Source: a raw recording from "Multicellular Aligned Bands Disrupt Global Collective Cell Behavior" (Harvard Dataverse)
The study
The authors confine primary pig aortic valve interstitial cells to circular collagen islands, nominally 400 µm across, microcontact-printed on soft (about 20 kPa) polyacrylamide gels, and study how the cells behave as a group. The cell type is inferred from the paper; the files are unlabelled.

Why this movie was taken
It is one of a set of islands imaged daily with calcium depleted by 1 mM EDTA from 24 or 48 h after seeding. As general background, calcium is needed for cadherin-based cell-cell contacts. Here EDTA starts at 48 h and stays to the end; its addition is inferred to come just after frame 2, so frames 1 and 2 precede it. Grey is 20x phase contrast, with no fluorescent marker; 0.70 µm per pixel, field 694 µm. There are only 4 frames, at one stage position: culture day 1 (about 24 h after seeding; 0.0 h), day 2 (23.9 h), day 3 (47.1 h) and day 4 (70.8 h). Single cells cannot be followed between frames; focus, contrast and position vary between visits. Images were binned 2x2, background-evened, shown at one fixed contrast and not registered. This movie contains no untreated island for comparison.

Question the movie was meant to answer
How do the arrangement and shape of cells on the island compare from day to day, before and after calcium depletion?

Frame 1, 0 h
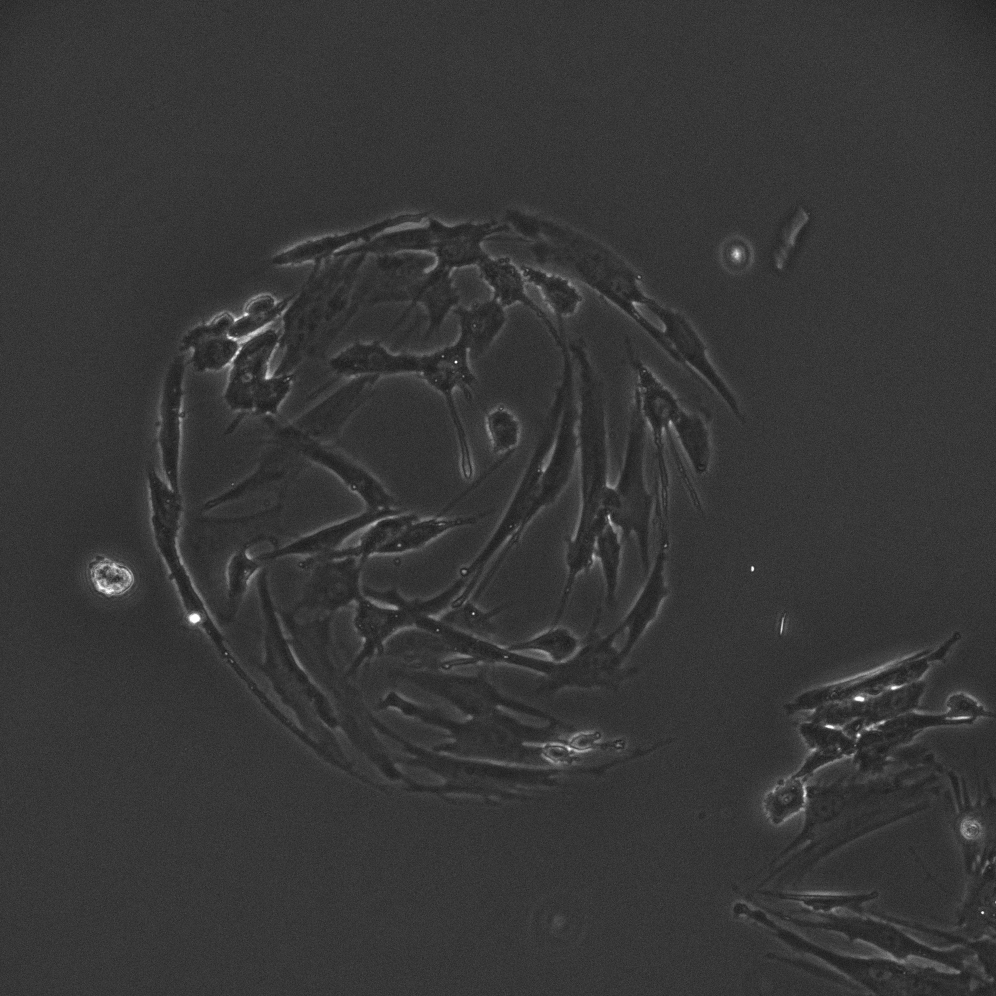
These are valve interstitial cells, the fibroblast-like cells that maintain the collagen matrix of the aortic valve and, in disease, can become contractile myofibroblasts. Here they grip a printed collagen disc through integrins, and their actomyosin pulls on the soft gel beneath. In other work, cadherin junctions, which need extracellular calcium, couple such pulling between neighbours, while crowding and a confining edge can align spindle-shaped cells even without strong junctions. Removing calcium later should test how far the group's arrangement depends on those contacts, although EDTA may also weaken integrin adhesion, which needs divalent cations.

About a day after seeding, still in normal calcium, the cells have attached and spread but have not filled the island. Most of those at the rim are long and thin and lie along the boundary, probably because adhesion ends where the collagen does; the lower right of the rim is still largely empty, and a few compact cells cluster at the upper left. The gel between this island and a neighbour partly in view holds only rounded, unspread cells. Inside, order is patchier: one side holds roughly parallel spindles that sweep in an arc, whereas elsewhere branched and broad, flat cells point in various directions around bare gaps. Many cells touch by their tips or flanks, but phase contrast cannot show whether cadherin junctions join them. The edge therefore already guides the outer cells, while the interior remains a loose network.

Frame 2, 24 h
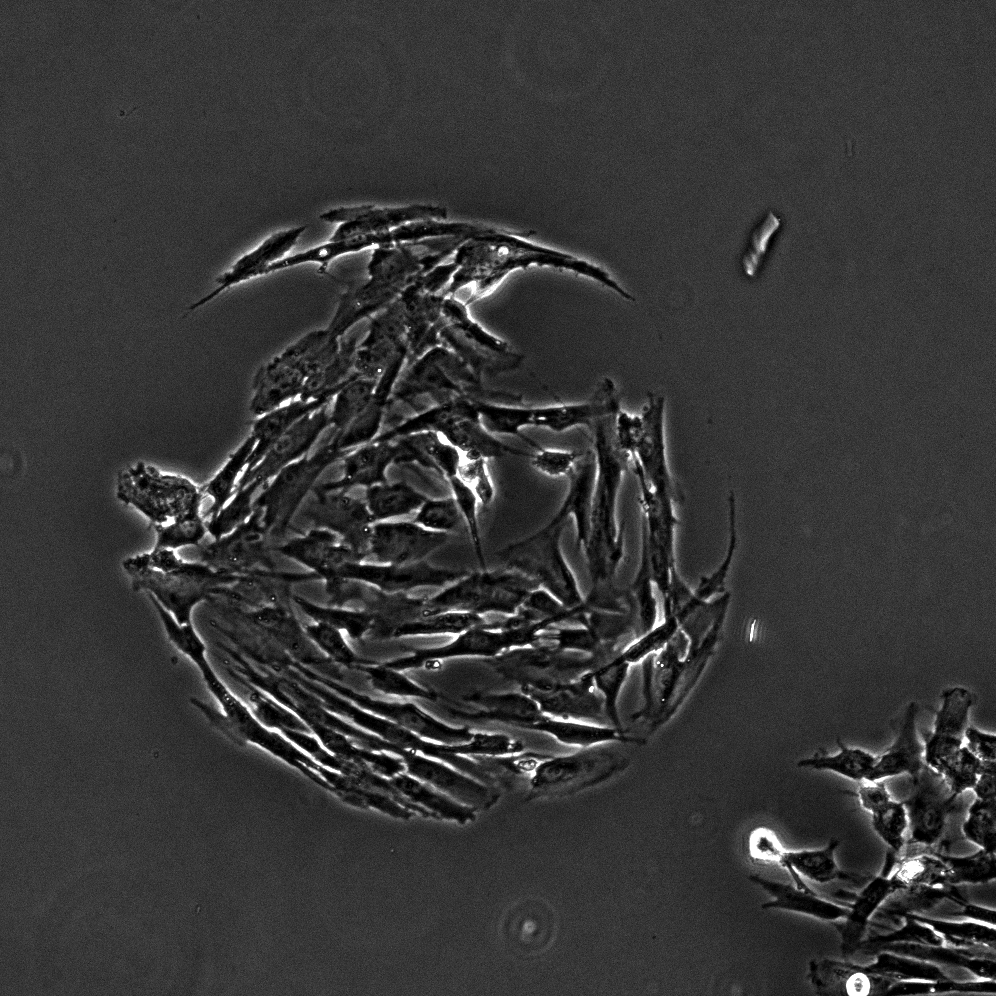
Still in normal calcium, the cells have become a denser, more interconnected group, with neighbours packed into local bundles. Many more cell bodies now occupy the lower half and centre, probably through division plus inward movement, since the bare gel leaves migrating cells little to grip. Spindles lie side by side along the lower rim, others run across the middle, and a third set meets them steeply on one flank, so alignment is strong locally but does not form one island-wide pattern. Crowding of elongated cells could produce such domains without strong junctions.

The group has exchanged one stretch of boundary for others rather than simply losing edge. Cells now line the lower right, which was open a day ago, but they have left stretches on both sides of the upper arc, which remains joined to the interior by a narrow cluster. Tension between linked cells may have pulled them inward, but local loss of adhesion or collagen, or simple migration, would look similar. The edge guides cells, then, without holding them there permanently. This is the pre-EDTA reference; sharper contrast here could be focus rather than thicker cells.

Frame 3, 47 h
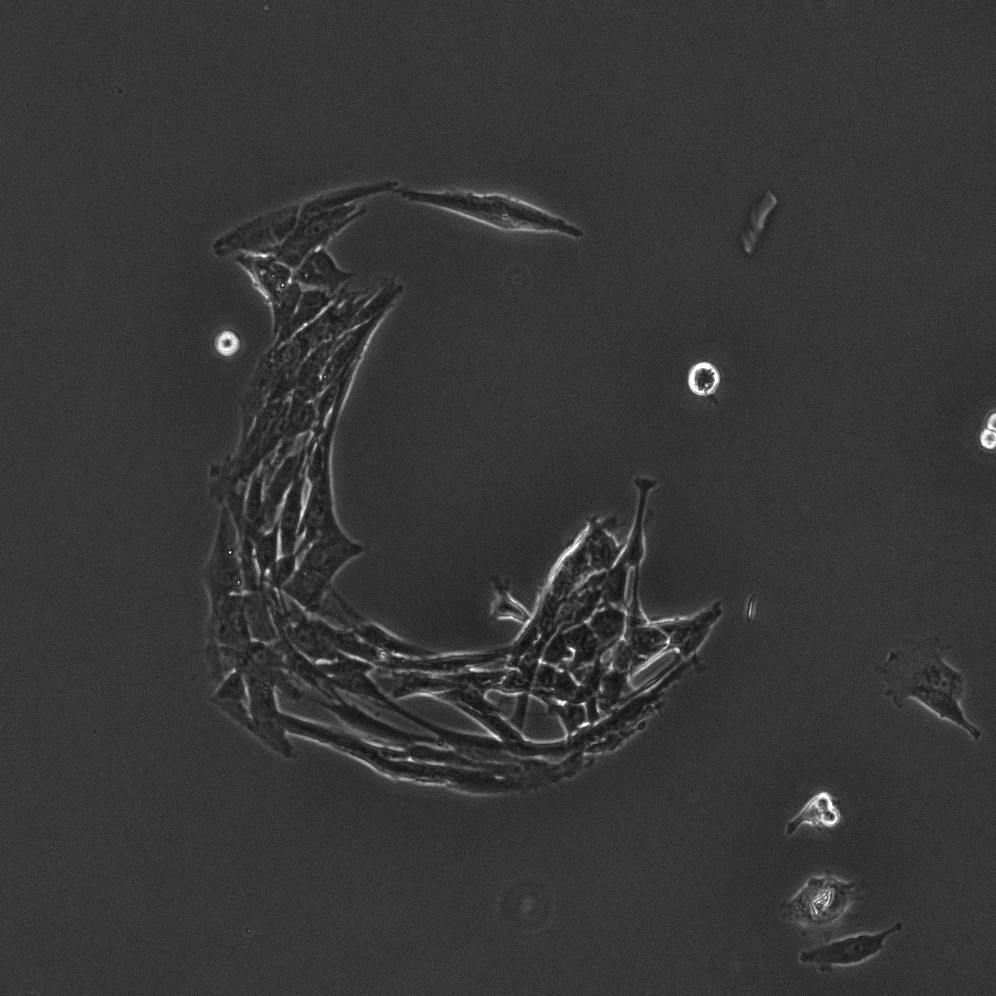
The group has lost its interior and its right flank and pulled into a crescent, about a day after the presumed calcium depletion. Cells have cleared the centre and the right flank, widening the gap already open at the upper right, while the lower rim and a few upper cells still hold near the former boundary; cover of the disc has fallen from about 80% to under half. The left arm has also drawn in, and its outer edge now lies roughly 50–85 µm inside the old boundary. Most remaining cells run side by side along the band, whose inner margin is smooth, concave and drawn out into points. That shape suggests actomyosin tension between surviving anchorages, and hence some remaining mechanical linkage.

Cells have not scattered into singles: many stay closely apposed, including compact, polygonal ones at the lower right, though contact alone does not prove working cadherin junctions. The neighbouring island is reduced to a few separate cells, and rounded cells appear on the gel, so detachment probably contributed to the loss as well as retraction. Weakened integrin adhesion under EDTA could contribute, but three other islands treated on the same schedule still fill most of their discs on this day. With gaps already opening here beforehand, weak local attachment to the collagen or gel is a likely partner, though there is no untreated island to test this.

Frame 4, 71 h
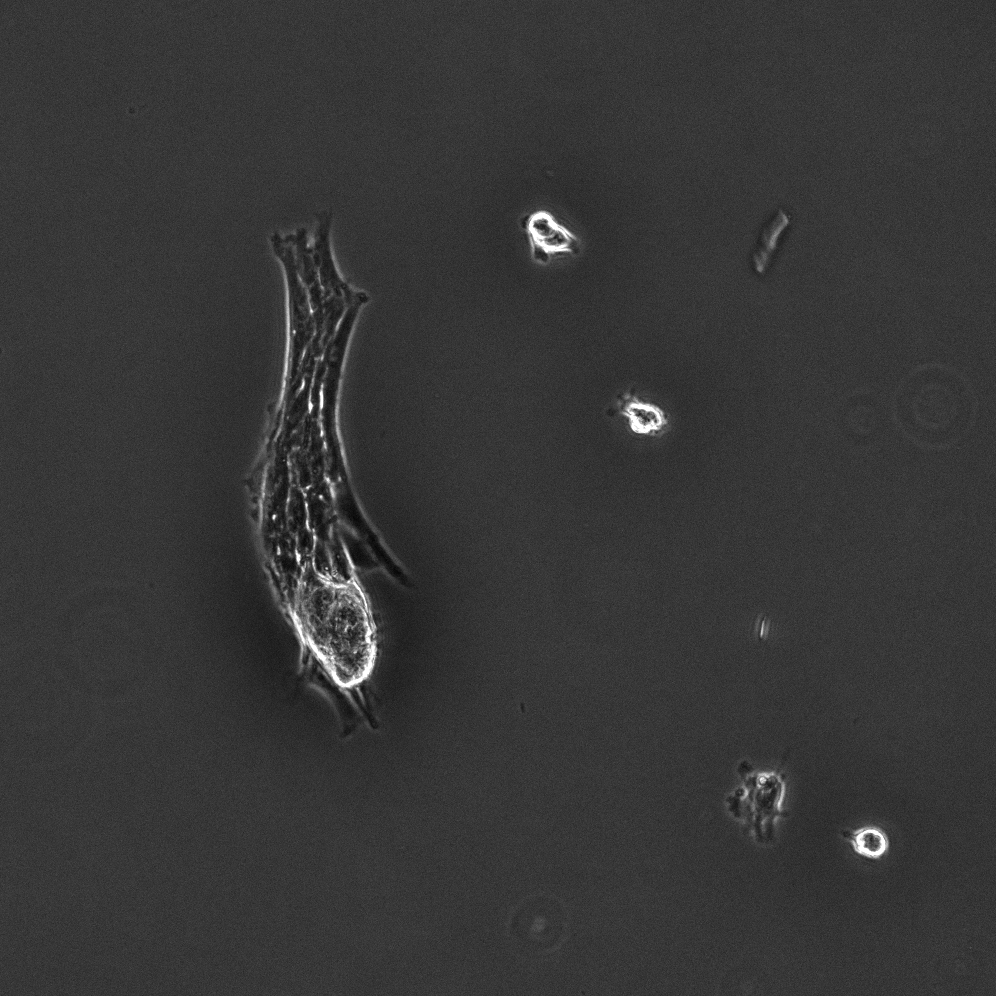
The group has collapsed further, from a crescent into one strap of long cells along its former left arm, covering about a fifth of the disc. The lower arm is gone, and a thick, bright-rimmed mass now sits at the strap's lower end. It is probably a multicellular clump of cells that recoiled when that arm lost its hold, although some cells may have detached and been lost. Along the strap, cells lie parallel to its length, its upper flanks bow inward, and pointed feet grip at both ends and along the inner side. Most of its outer edge lies about 85 µm inside the old boundary, so alignment now probably follows tension between the remaining anchorages more than the circular edge.

The separate cells or small clumps left on the right and around the neighbouring island are mostly rounded or shrunken, consistent with failing substrate adhesion. Cohesion seems to outlast grip: contractile cells probably pull together as anchorages fail. Residual calcium, other adhesion molecules or shared matrix could hold them together. Other islands given EDTA on the same schedule are still well-covered discs on this day, so collapse is not the general response to the treatment. EDTA may have tipped a weakly attached island, but without an untreated one its contribution cannot be separated from contraction or loss of collagen attachment.

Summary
Valve interstitial cells grip printed collagen and pull on it and on one another, so their arrangement reflects the balance between adhesion, crowding and contractile tension. At 0 h, long cells lined most of the island's edge, except at the lower right, while the interior was a loose, gapped network. By 24 h, still in normal calcium, the group had become denser, covering about 80% of the disc in locally parallel bundles of several directions; it had filled the lower right rim but left parts of the upper boundary. At 47 h, about a day into presumed calcium depletion, the centre and right flank had emptied and the remaining cells formed a cohesive crescent over less than half the disc, with cells running along its arms. By 71 h only a strap remained along the former left arm, over about a fifth of the disc, with a thick mass at its lower end and a few rounded or shrunken cells elsewhere. The likeliest reading is that contractile cells pulled together as anchorages failed, with some cells detaching. Three other islands given EDTA on the same schedule stayed well covered through the same days, so weak local attachment, including loss of collagen from the gel, probably contributed here.

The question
Partly answered. Before EDTA (frames 1 and 2), cells were mostly elongated, following the rim where they occupied it and forming differently oriented domains inside. Afterwards, frame 3 shows cells aligned along a crescent, with a patch of compact, polygonal cells at the lower right; frame 4 shows long, parallel cells in a strap that no longer follows the circle. Calcium depletion was therefore followed by loss of coverage, but not by general scattering or loss of local alignment. This outcome is not typical of its group: the three same-schedule islands compared kept most of their discs covered with aligned, closely packed cells. The movie cannot show that EDTA caused the collapse: gaps opened beforehand, days are widely spaced, and there is no untreated island.

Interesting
1. The thick mass at 71 h may be a contractile aggregate, formed when the lower arm lost its anchorage and recoiled. I am fairly confident that it is multicellular, less so about its origin. Imaging every few minutes, with nuclear and viability labels and with or without a myosin inhibitor, would test this.

2. The neighbouring island, partly in view, was densely occupied at 24 h but reduced to separate cells by 47 h, while this group stayed joined; the stage shift between visits is too small to explain the loss. Two adjacent islands failed while three elsewhere on the same schedule held, which suggests a local defect in collagen or gel attachment. Confidence is moderate that the failure is local, low about the reason. Fluorescent collagen and many islands, treated and untreated, would separate these.

3. The compact, polygonal patch at 47 h suggests close contacts persisting in low calcium, or simply crowding after retraction. By contrast, two islands given EDTA from 24 h after seeding thinned into separate spindles that still kept the circular outline. Contacts established before depletion may therefore resist it better, but islands differ and the junctions are a guess. Staining for N-cadherin, cadherin-11 and β-catenin, plus measuring free calcium, would help distinguish the possibilities.

